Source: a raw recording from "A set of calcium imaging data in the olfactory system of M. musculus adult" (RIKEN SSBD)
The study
In vivo two-photon GCaMP imaging of sensory neurons, their axon terminals in olfactory bulb glomeruli, and mitral/tufted cells, comparing activity during different nasal airflows and odors at several dilutions.

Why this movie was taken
It is one of a series pairing benzaldehyde or valeraldehyde (1:100) with periodic or continuous airflow. Here the labels suggest valeraldehyde with continuous airflow in place of sniff pulses; the odor itself may be pulsed. The target is mitral/tufted cells, inferred to be their dendrites in glomeruli. GCaMP variant not recorded; it brightens when calcium rises. Both panels show the same 509 x 24 µm strip, 0.66 µm per displayed pixel. Top: fluorescence, gray. Bottom: dF/F against the mean of 39-44 s (black no change; red, yellow, white increases; blue, cyan decreases). Frames are 0.106 s apart, each the mean of 3 scans, covering 39.0-80.8 s of an 81 s recording. Stimulus times are unknown. There is no motion or bleaching correction, so shifts or drift can mimic dF/F changes; blurring and the narrow strip limit detail.

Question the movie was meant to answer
Does mitral/tufted fluorescence change during valeraldehyde under continuous airflow, and if so when, where and in which direction?

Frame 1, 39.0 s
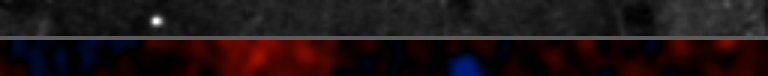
The mitral and tufted cells are the olfactory bulb's output neurons. Each typically sends an apical dendrite into one glomerulus, where it branches and receives glutamate from sensory axons that share one odorant receptor. Periglomerular and granule cells inhibit them, so an odor can excite some glomerular channels and suppress others. In normal breathing, each inhalation delivers odor in a pulse and, in other work, airflow alone also drives some sensory neurons mechanically, so output often follows the sniff. Continuous airflow should remove that rhythm, testing what valeraldehyde does without it.

The dendrites now sit near their recent average, with dim, diffuse GCaMP fluorescence like that of densely packed fine processes. That average need not mean silence: in companion recordings of this strip with periodic airflow, the brighter neuropil beyond the widest gap pulses every 0.6 s before any odor, so steady air may be holding it tonically active here. The dark gaps are probably unlabelled tissue or blood vessels. One compact bright body, several micrometres across, barely registers in dF/F, so it may be a strongly labelled cell or autofluorescent material rather than an active one.

One patch roughly 75 µm wide, about the size of a glomerulus, sits modestly above its own 39-44 s average, while a smaller spot sits below. Because this frame lies inside that baseline, the patch could reflect spontaneous activity, calcium still decaying from earlier input, or tissue drift; nothing yet identifies an odor response.

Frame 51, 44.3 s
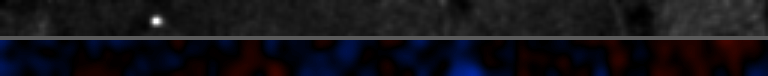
The mitral/tufted dendrites have settled to a low, fluctuating baseline, with no sustained odor response yet. The glomerulus-sized patch that began above its average is back to it within about 0.4 s and flickers up again only briefly, near 42.3 s. That time course fits GCaMP signal decaying after brief calcium rises, perhaps spontaneous firing, and argues against slow drift.

The more strongly fluorescent neuropil beyond the widest dark gap brightens separately near 41.7 s and is back near baseline by 42.5 s. If these are calcium signals, neighbouring glomerular channels are fluctuating independently, as expected from spontaneous activity, rather than following a shared airflow rhythm. Companion recordings with periodic airflow show such a rhythm plainly at this stage; here it is absent.

The small spot below average at the start brightens in sub-second bursts, near 39.5, 41.0 and 42.4 s, and falls below average between them. Its whole rounded profile, about 20 µm across, changes brightness in place while the bright body stays still, so it is probably a spontaneously active cell or dendritic tuft cut by the strip's edge rather than a process shifting in focus.

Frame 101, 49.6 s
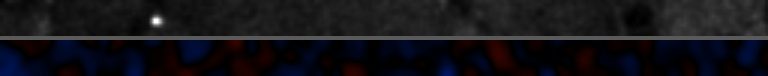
The mitral/tufted dendrites stay near their average calcium, and no glomerular channel shows a sustained rise or fall by 49.6 s. Either valeraldehyde has not yet arrived, or any response here is too small to stand out from the background.

The brighter neuropil beyond the widest dark gap fluctuates most coherently: it starts slightly above baseline, dips below near 46 s, rises again near 47.8 s and is close to baseline at the end. Because this patch changes together and then reverses, weak fluctuation in the input to one glomerulus is possible, but slight focus movement could do the same. The dip is too brief to call inhibition. No region pulses at the 0.6 s interval that periodic airflow imposes on this strip in companion recordings, so steady air indeed seems to remove the sniff rhythm.

The rounded structure beside the narrower gap brightens in bursts of a few tenths of a second near 46.5 and 47.2 s and dims between them, as expected of a cell or dendritic tuft firing on its own. The compact bright body remains steady, still giving no sign of activity.

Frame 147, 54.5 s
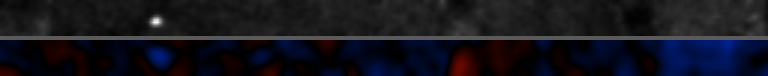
The mitral/tufted dendrites beyond the widest dark gap end this interval with a slight, coherent fall in calcium signal, possibly as one glomerular channel briefly loses tonic drive. This neuropil stays near baseline through 52.9 s, dips near 53.6 s, recovers by 54.0 s, and is more uniformly below baseline from 54.2 to 54.5 s. The fall covers about 50 µm, a plausible glomerular width, and is about three times the usual frame-to-frame fluctuation; earlier dips near 43 and 46 s reached about twice. If steady air keeps these cells firing, a small change in flow or early inhibition from neighbouring glomeruli could cause it, but an ordinary spontaneous fluctuation is nearly as likely.

Tissue movement also remains possible: in the single frame at 54.5 s the compact bright body dims. The neuropil dip, however, appears before that.

Earlier, near 50.2 s, the central neuropil and the rounded structure beside the narrower gap brighten together for about 0.3 s and fade. Both look like brief spontaneous activity. No glomerulus is clearly excited yet.

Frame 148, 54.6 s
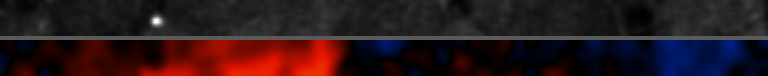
Mitral/tufted dendrites in the middle of the strip abruptly load with calcium, the first strong excitation here and the best candidate so far for a valeraldehyde response. Within one frame (about 0.1 s), roughly 130 µm of neuropil goes from patchy baseline to well above it, with a weaker rise flanking the bright body. That is wide for one mouse glomerulus, so two neighbours may be responding; the median adult diameter is about 78 µm (PMC12686850). The sharp far border fits a glomerular edge. Such near-simultaneous onset suggests a synchronous volley from sensory axons, probably reinforced by glutamate spillover and electrical coupling between sister cells. A single frame cannot show whether this is sustained.

Brief tissue movement is less likely: the bright body returns to its usual brightness as the rise appears. The slight dip beyond the widest gap persists despite that return, so movement of the body's kind does not explain it. Because it began about 0.4 s earlier, this excitation cannot have started it, and it is still too small to call suppression.

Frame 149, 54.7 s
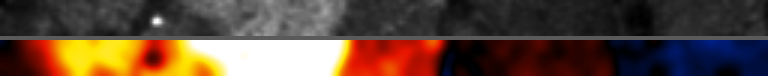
The excitation is now clearly real: mitral/tufted dendrites are loading with calcium, and within 0.1 s the central neuropil brightens several-fold more than before, visibly even in raw fluorescence. The bright body stays in place, so tissue movement cannot explain it. The fast climb fits a burst of firing driven by converging sensory axons, with GCaMP still catching up, and valeraldehyde is the probable trigger.

The response falls into steps: a core of about 110 µm, a weaker zone around the bright body, and a third of about 60 µm that was near baseline a frame ago and now rises as far as the narrower gap. The sharp edges suggest separate glomeruli with different sensitivity or delay, though out-of-focus light may add to the flanks. The bright body's smaller fractional rise fits a high-baseline or inactive structure.

Beyond the widest gap, calcium remains below baseline, and the weak dip now reaches the far end, previously spared. Lateral inhibition could be helping, but one frame cannot show that.

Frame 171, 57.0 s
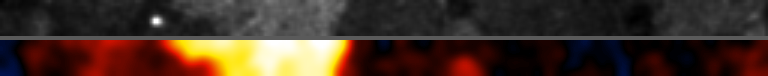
Mitral/tufted output has locked into repeated volleys about 0.6 s apart, with crests near 54.9, 55.5, 56.1 and 56.7 s. Between volleys, calcium in the core falls to about half of its peak rise, which the dF/F display clips but raw fluorescence shows. The zone around the bright body falls to about a fifth of its peak, and the 60 µm zone to a quarter or less. The core may receive stronger input, keep firing between volleys or clear calcium more slowly.

Their shared timing indicates a common drive. Odor pulses are likelier than breathing: no such rhythm preceded the response, and companion recordings repeat the same 0.6 s, the interval of the artificial sniffs used in this series.

Other channels behave differently. Neuropil between the gaps responds mainly once, peaking at 54.9 s and largely fading by 55.2 s. The rounded structure beside the narrower gap joins late, strongest from 55.0 to 55.6 s and again near 56.9 s, with its own timing. Beyond the widest gap the dip has gone by 55.1 s and becomes a slight rise, so it was not lasting suppression. In contrast, the thin process bordering that gap dims by up to about 40% at 55.3 s without changing place, a better candidate for odor-linked suppression.

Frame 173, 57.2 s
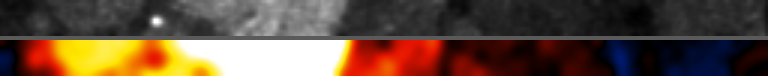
Another excitatory volley reloads the mitral/tufted dendrites with calcium. Within about 0.2 s of the 57.0 s trough, the zone around the bright body climbs from a modest residue, about a sixth of its next crest, to a strong response. The rise begins across most of this zone at once, fitting synchronous glutamate release from sensory axons better than activity spreading from the core. The 60 µm zone rises more weakly, most clearly in the second 0.1 s, so its glomerulus may be less sensitive or driven slightly later. The bright body stays in place, making tissue movement an unlikely cause.

The core rises too, roughly doubling its signal above baseline, visibly in raw fluorescence. It follows the same volleys on top of a higher calcium level. The onset arrives on the 0.6 s schedule of the earlier ones, as pulsed odor would produce.

The thin process bordering the widest gap dims as the volley crests, opposite to the core, as expected if inhibition follows each volley. The neuropil beyond that gap dips only slightly, within its background fluctuations.

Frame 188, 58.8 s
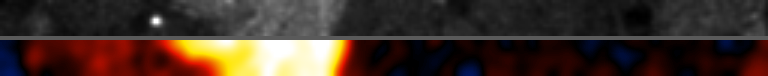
Mitral/tufted dendrites keep following volleys on a steady 0.6 s schedule. The zone around the bright body crests near 57.3, 57.9 and 58.5 s, each time almost fully, and is low near 57.7, 58.2 and 58.8 s. The 60 µm zone follows the same schedule and ends near baseline. The core swings with them, falling to about half of its peak at each trough, so calcium is cleared no further now than between the first volleys.

What does change is crest height, and it differs by channel. The core's crests stay constant, those around the bright body have shrunk by roughly a quarter since onset, and those of the 60 µm zone have more than halved. That selective decline fits sensory adaptation or growing inhibition in the less strongly driven glomeruli, rather than fading odor, which should weaken every channel unless the core is saturated.

The thin process bordering the widest gap continues to dim with the crests and partly recover in the troughs. Neuropil beyond that gap dips slightly around some volleys and is near baseline at 58.8 s, within background flicker.

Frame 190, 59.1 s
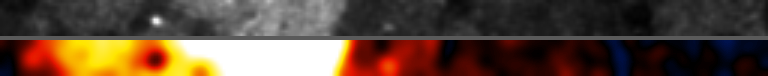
Mitral/tufted dendrites reload with calcium in another strong volley, showing that sensory drive has not been lost to odor decline, receptor adaptation or accumulating inhibition. Across about 0.2 s, the neuropil around the bright body climbs from its trough to a strong response, rising over most of its width within the first 0.1 s. The core rises from about half to nearly its full peak, visibly in raw fluorescence. Near-simultaneous loading fits synchronized sensory-axon input to separate glomerular channels better than spread from the core.

This volley comes about 0.6 s after the last, so regular that a fixed external pulse, probably of odor, is a better explanation than breathing. The 60 µm zone again responds weakly, mainly in the second 0.1 s. A fine labelled spot brightens within it, as in earlier volleys, so it is probably an active process or small cell. The bright body's fractional change stays low. Beyond the widest gap, slight dips remain within background flicker, giving no clear evidence of inhibition there.

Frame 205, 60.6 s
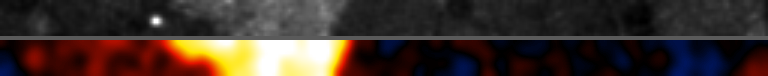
The mitral/tufted dendrites complete two more load-and-clear cycles while the odor response persists. Around the bright body, calcium is low near 59.5 s, high at 59.7 s, low at 60.0 s, high at 60.3 s and low again by 60.6 s. The spacing stays at 0.6 s with almost no drift, more like a timed odor pulse than an animal's breathing. In comparable preparations, breathing is often routed through a tracheal tube and bypasses the nose (PMC6597857), although the arrangement here is not recorded.

The zone around the bright body drops to about a fifth of its peak in each trough, so its dendrites probably fire mainly during each volley. The core keeps about half of its rise, consistent with stronger input, firing that continues between volleys or slower clearance.

The 60 µm zone cycles in step and empties almost completely, at crests now well under half its first. The bright body shifts by only a fraction of a micrometre, too little to make swings of this size. The thin process bordering the widest gap dims at each crest and recovers partly between them, in antiphase to the core, which fits volley-linked inhibition of that process. Patchy dips in the neuropil beyond the gap span both a peak and a trough, so they do not show such locking.

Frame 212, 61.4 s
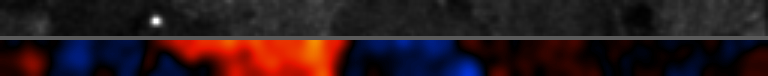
The mitral/tufted dendrites have lost their rhythmic drive. After the 60.3 s crest, the tenth since onset, the next volley was due near 60.9 s but never comes, and calcium in the core falls steadily through 61.4 s with a time constant of about 0.4 s. The whole core fades together, visibly in raw fluorescence, while keeping its borders, as expected when firing drops and dendrites clear calcium. The core still stands well above baseline, so some firing could persist. After six seconds of volleys, odor offset is the simplest explanation.

The neuropil around the bright body and the 60 µm zone slip below baseline by about 60.9 s and largely stay there, and the rounded structure beside the narrower gap falls with them. The dip around the bright body is about four times its usual fluctuation and recurs in the companion repeat, so brief post-odor inhibition or reduced tonic firing is more likely than a tissue shift. The thin process bordering the widest gap does the reverse, regaining its pre-odor brightness as the volleys end, which strengthens the case that odor had been suppressing it. Neuropil beyond that gap shows only a slight, transient rise.

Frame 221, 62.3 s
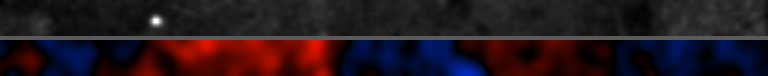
The mitral/tufted dendrites in the core keep clearing calcium without a new volley, which makes odor offset more convincing; at the 0.6 s spacing, three volleys have now been missed. The core fades by roughly half from 61.4 to 62.3 s with no rebound, and its border with the 60 µm zone stays put, fitting decay within one glomerular territory. Some of this tail is probably slow GCaMP unbinding; weak continued firing could add to it.

Meanwhile a different channel becomes active. Neuropil between the two gaps, which responded mainly at odor onset, rises across most of its roughly 80 µm from about 61.5 s and peaks from 61.8 to 62.2 s at about half the height of that first response. It is small but many times its usual fluctuation, and the companion repeat shows a similar hump at nearly the same delay, so it is probably an odor-offset response, perhaps release from inhibition as the core quietens.

The 60 µm zone stays slightly below baseline even at 61.7 s, when the rounded structure beside the narrower gap briefly brightens, so the two vary independently. Post-odor inhibition or lost tonic input is plausible, though slow drift is not excluded. The zone around the bright body returns close to baseline, and the neuropil beyond the widest gap turns slightly below it, within its usual range.

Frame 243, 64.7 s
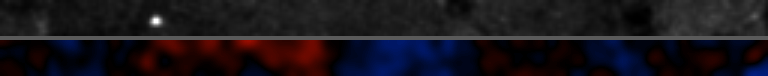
The mitral/tufted dendrites in the core are now in a slow, weak tail. Calcium signal falls further to about 63.5 s, then levels off slightly above baseline, with only a brief flicker near the far border at 64.2 s. No volley has come for over four seconds, so odor delivery has almost certainly ended. Airflow probably continues, since in companion recordings with periodic airflow its 0.6 s pulses still drive this strip at the same stage; steady air gives no such rhythm to follow. The flattening is hard to explain by a single fast calcium decay; weak firing sustained by airflow, lingering odor, slow GCaMP unbinding or baseline drift could each contribute.

The neighbouring 60 µm zone stays below baseline throughout, directly against the still-elevated core and at an unmoving border. Post-odor inhibition or lost tonic input is plausible, but local drift remains possible.

The neuropil between the gaps has settled back to near baseline after its brief rise. Neuropil beyond the widest gap dips, most uniformly at 63.1 s, and is near baseline by 64.2 s, like its pre-odor fluctuations.

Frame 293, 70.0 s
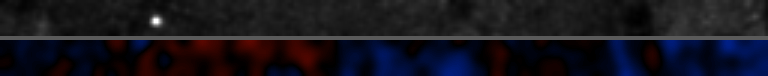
The mitral/tufted dendrites in the core hold a weak calcium signal nearly nine seconds after the rhythmic volleys stopped, and they are no longer simply decaying. The core brightens briefly near 66.7 s and again around 69 s, when the half nearer the 60 µm zone rises most, then is weak by 70.0 s, while the half near the bright body changes less. These events are irregular and under a tenth the size of the odor volleys, so the odor rhythm has not returned. Brief spontaneous, airflow-linked or residual-odor firing is possible, and the uneven rise hints that the core holds more than one glomerular channel.

The 60 µm zone stays slightly below baseline, now joined much of the time by neuropil beyond the widest gap. That gap has a darker near edge and a brighter far edge, and its pattern has shifted by roughly half a micrometre since before the odor, so slight tissue displacement contributes there. Drift or bleaching therefore competes with post-odor inhibition for these small, slow deficits, and could also distort the core's weak tail.

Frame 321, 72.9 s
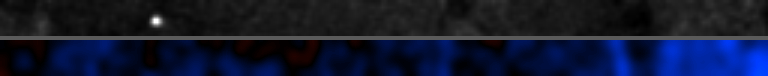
Mitral/tufted dendrites across most of the strip drop together to below-baseline signal by 72.9 s, within about half a second. The fall is deepest beyond the widest gap, where raw fluorescence visibly dims; this neuropil was near baseline at 70.5 s and only slightly low through 72.4 s. Shared loss of tonic firing is the likely cause, probably because nasal airflow stopped. Companion recordings show the same fall at the same delay after odor onset, about 18 s, and those with periodic airflow lose their 0.6 s pulses then. The neuropil beyond the gap, which pulses with air in those recordings, would have the most airflow-driven calcium to lose. The bright body barely changes or moves, which argues against uniform dimming, and repetition at a fixed delay argues against a chance focus shift.

Before this, the core was still fluctuating: the same two patches near its border with the 60 µm zone strengthen at 70.5 s and again at 72.4 s, probably weak recurrent input to fixed dendrites. The core then falls to baseline or just below, with the rest, so its late tail was probably held up by airflow-dependent firing rather than slow GCaMP unbinding.

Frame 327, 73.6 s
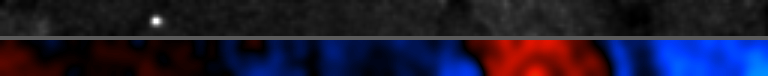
Mitral/tufted dendrites between the two dark gaps now load with calcium as a separate glomerular channel switches on; earlier they responded mainly at odor onset and offset. About 80 µm of neuropil, a plausible glomerular width, is just below baseline at 73.0 s, begins rising at 73.1 s and keeps climbing to 73.6 s, visibly in raw fluorescence. This half-second climb is slower than the odor volleys, suggesting sustained or poorly synchronized firing. The likely trigger is the probable stop in airflow, because companion recordings in which this channel was quiet beforehand show a rise after the same fall.

Beyond the widest gap, the signal keeps falling along a smooth curve with a time constant of roughly 0.7 s, as GCaMP would when tonic firing ends. Because its fall came about half a second first, inhibition from the newly active channel cannot have started it. The reverse is plausible: once the air-driven glomerulus falls silent, interneurons it excited may release the channel between the gaps. The bright body stays in place, so tissue movement is a weaker explanation for these opposite changes.

The strip as a whole has not stayed low: neuropil around the bright body returns to slightly above baseline, while the former core stays weakly below.

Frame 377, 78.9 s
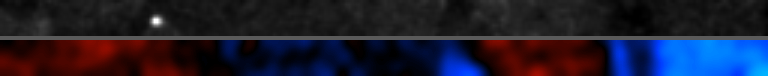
The mitral/tufted dendrites between the two gaps lose their calcium rise gradually rather than in one burst. Their signal peaks near 74.0 s, still holds more than half of that rise at 75.9 s and about a third at 78.9 s, a decline with a time constant of several seconds. Fast clearance after a burst would be much quicker, so firing probably persists and wanes.

Beyond the widest gap, neuropil sinks a little further until about 74.4 s and then stays low. It does not recover as the channel between the gaps quietens, so inhibition from that channel is unlikely to maintain it. Lost tonic, airflow-driven firing fits best: the fall was smooth and repeats at the same time in companion recordings, and faint texture at the far end keeps its place. Both edges of the gap dim too, and the thin process along it vanishes, so its labelled cells probably share the loss and make the gap look wider. The rounded structure beside the narrower gap also goes quiet. A lasting tilt or vessel change cannot be fully excluded.

Neuropil around and beyond the bright body rises modestly by 74.2 s and holds, as it does in the repeat with valeraldehyde, while the former core stays near or slightly below baseline. Some glomeruli thus gain activity when others lose it.

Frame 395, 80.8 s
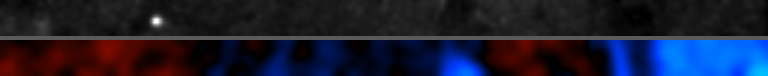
The mitral/tufted dendrites end the recording without any new volley. Neuropil around and beyond the bright body stays slightly above baseline, and that between the gaps has faded almost to it, while the former core and the 60 µm zone stay near or slightly below. A brighter patch at the near end at 80.5 s is gone by 80.8 s, so it is only flicker.

Beyond the widest gap, the deep deficit has held for about eight seconds, together with the gap's edges. A steady floor is what lost tonic drive should leave, if airflow stopped near 72.7 s and has not resumed. These dendrites would then have been active under air alone all along, and only its removal revealed this. A lasting tissue shift is less likely, because the same fall occurs at the same delay in companion recordings.

The strongest evidence is therefore excitation: rhythmic loading of the core and its flanks from 54.6 to about 60.6 s, probably driven by pulsed valeraldehyde. Decreases are smaller or later: one thin process dims in antiphase with the volleys, and the neuropil beyond the gap falls silent long after them. Without recorded stimulus times, the links to odor and airflow remain inferences.

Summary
Mitral and tufted cells carry the olfactory bulb's output. Their dendrites receive glutamate from sensory axons in glomeruli, and GCaMP reports the resulting calcium.

From 39 to 54.5 s the dendrites fluctuated weakly with no shared rhythm. At 54.6-54.7 s, roughly 100 µm of central neuropil, probably one or two glomeruli, loaded strongly with calcium. The zone around the bright body followed, and the 60 µm zone responded more weakly. Ten volleys followed, 0.6 s apart, until 60.3 s. Between them the core fell to about half of its peak and the flanks to a fifth or less. Crests shrank in the flanks but not in the core. Neuropil between the gaps responded mainly to the first volley, and a thin process bordering the widest gap dimmed with each one.

The rhythm then stopped. Most core calcium cleared by 63.5 s, leaving a weak, fluctuating tail, while neuropil between the gaps rose briefly near 62 s. At about 72.7 s most of the strip dropped together. The neuropil beyond the widest gap fell furthest and stayed low, the channel between the gaps brightened and waned over several seconds, and the zone around the bright body rose slightly.

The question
Largely yes. Mitral/tufted fluorescence clearly increases: the core and its flanks brighten from 54.6 to about 60.6 s, and the core decays afterward. The 54.7 and 59.1 s frames show this best, in raw fluorescence as well as dF/F, with the bright body in place. A companion recording with the same caption repeats the pattern, including its roughly six-second duration.

Decreases during odor are small and local. The best case is the thin process, which dims in antiphase with the volleys and recovers when they end, in both recordings. The zone around the bright body undershoots briefly afterward. The deep deficit beyond the widest gap is not an odor response: it begins about 18 s after odor onset, at the same delay in all companion recordings, and probably marks the end of airflow. Stimulus times are unrecorded, so valeraldehyde, continuous airflow and its end remain inferences.

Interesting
1. Output pulses every 0.6 s even though airflow is labelled continuous. The rhythm is absent before odor and has the same period in companion recordings, so pulsed odor is much likelier than breathing. The rhythm is certain, its source less so. Recording odor concentration and nasal pressure would settle it.

2. The core keeps half its calcium between volleys and does not tire, while the flanks nearly reset and their crests shrink, most in the 60 µm zone. Stronger input, continued firing or slower clearance could explain the core, and adaptation or inhibition the flanks. The difference is clear. A dilution series with sensory-axon imaging or electrical recording would test it.

3. The neuropil beyond the widest gap seems to be tonically driven by air: it pulses with periodic airflow in companion recordings and goes quiet here at about 72.7 s. The channel between the gaps brightens about half a second later, perhaps released from inhibition. Confidence is moderate, because the airflow stop is inferred. Repeated trials with logged airflow, blank air and a calcium-insensitive reference dye would decide.

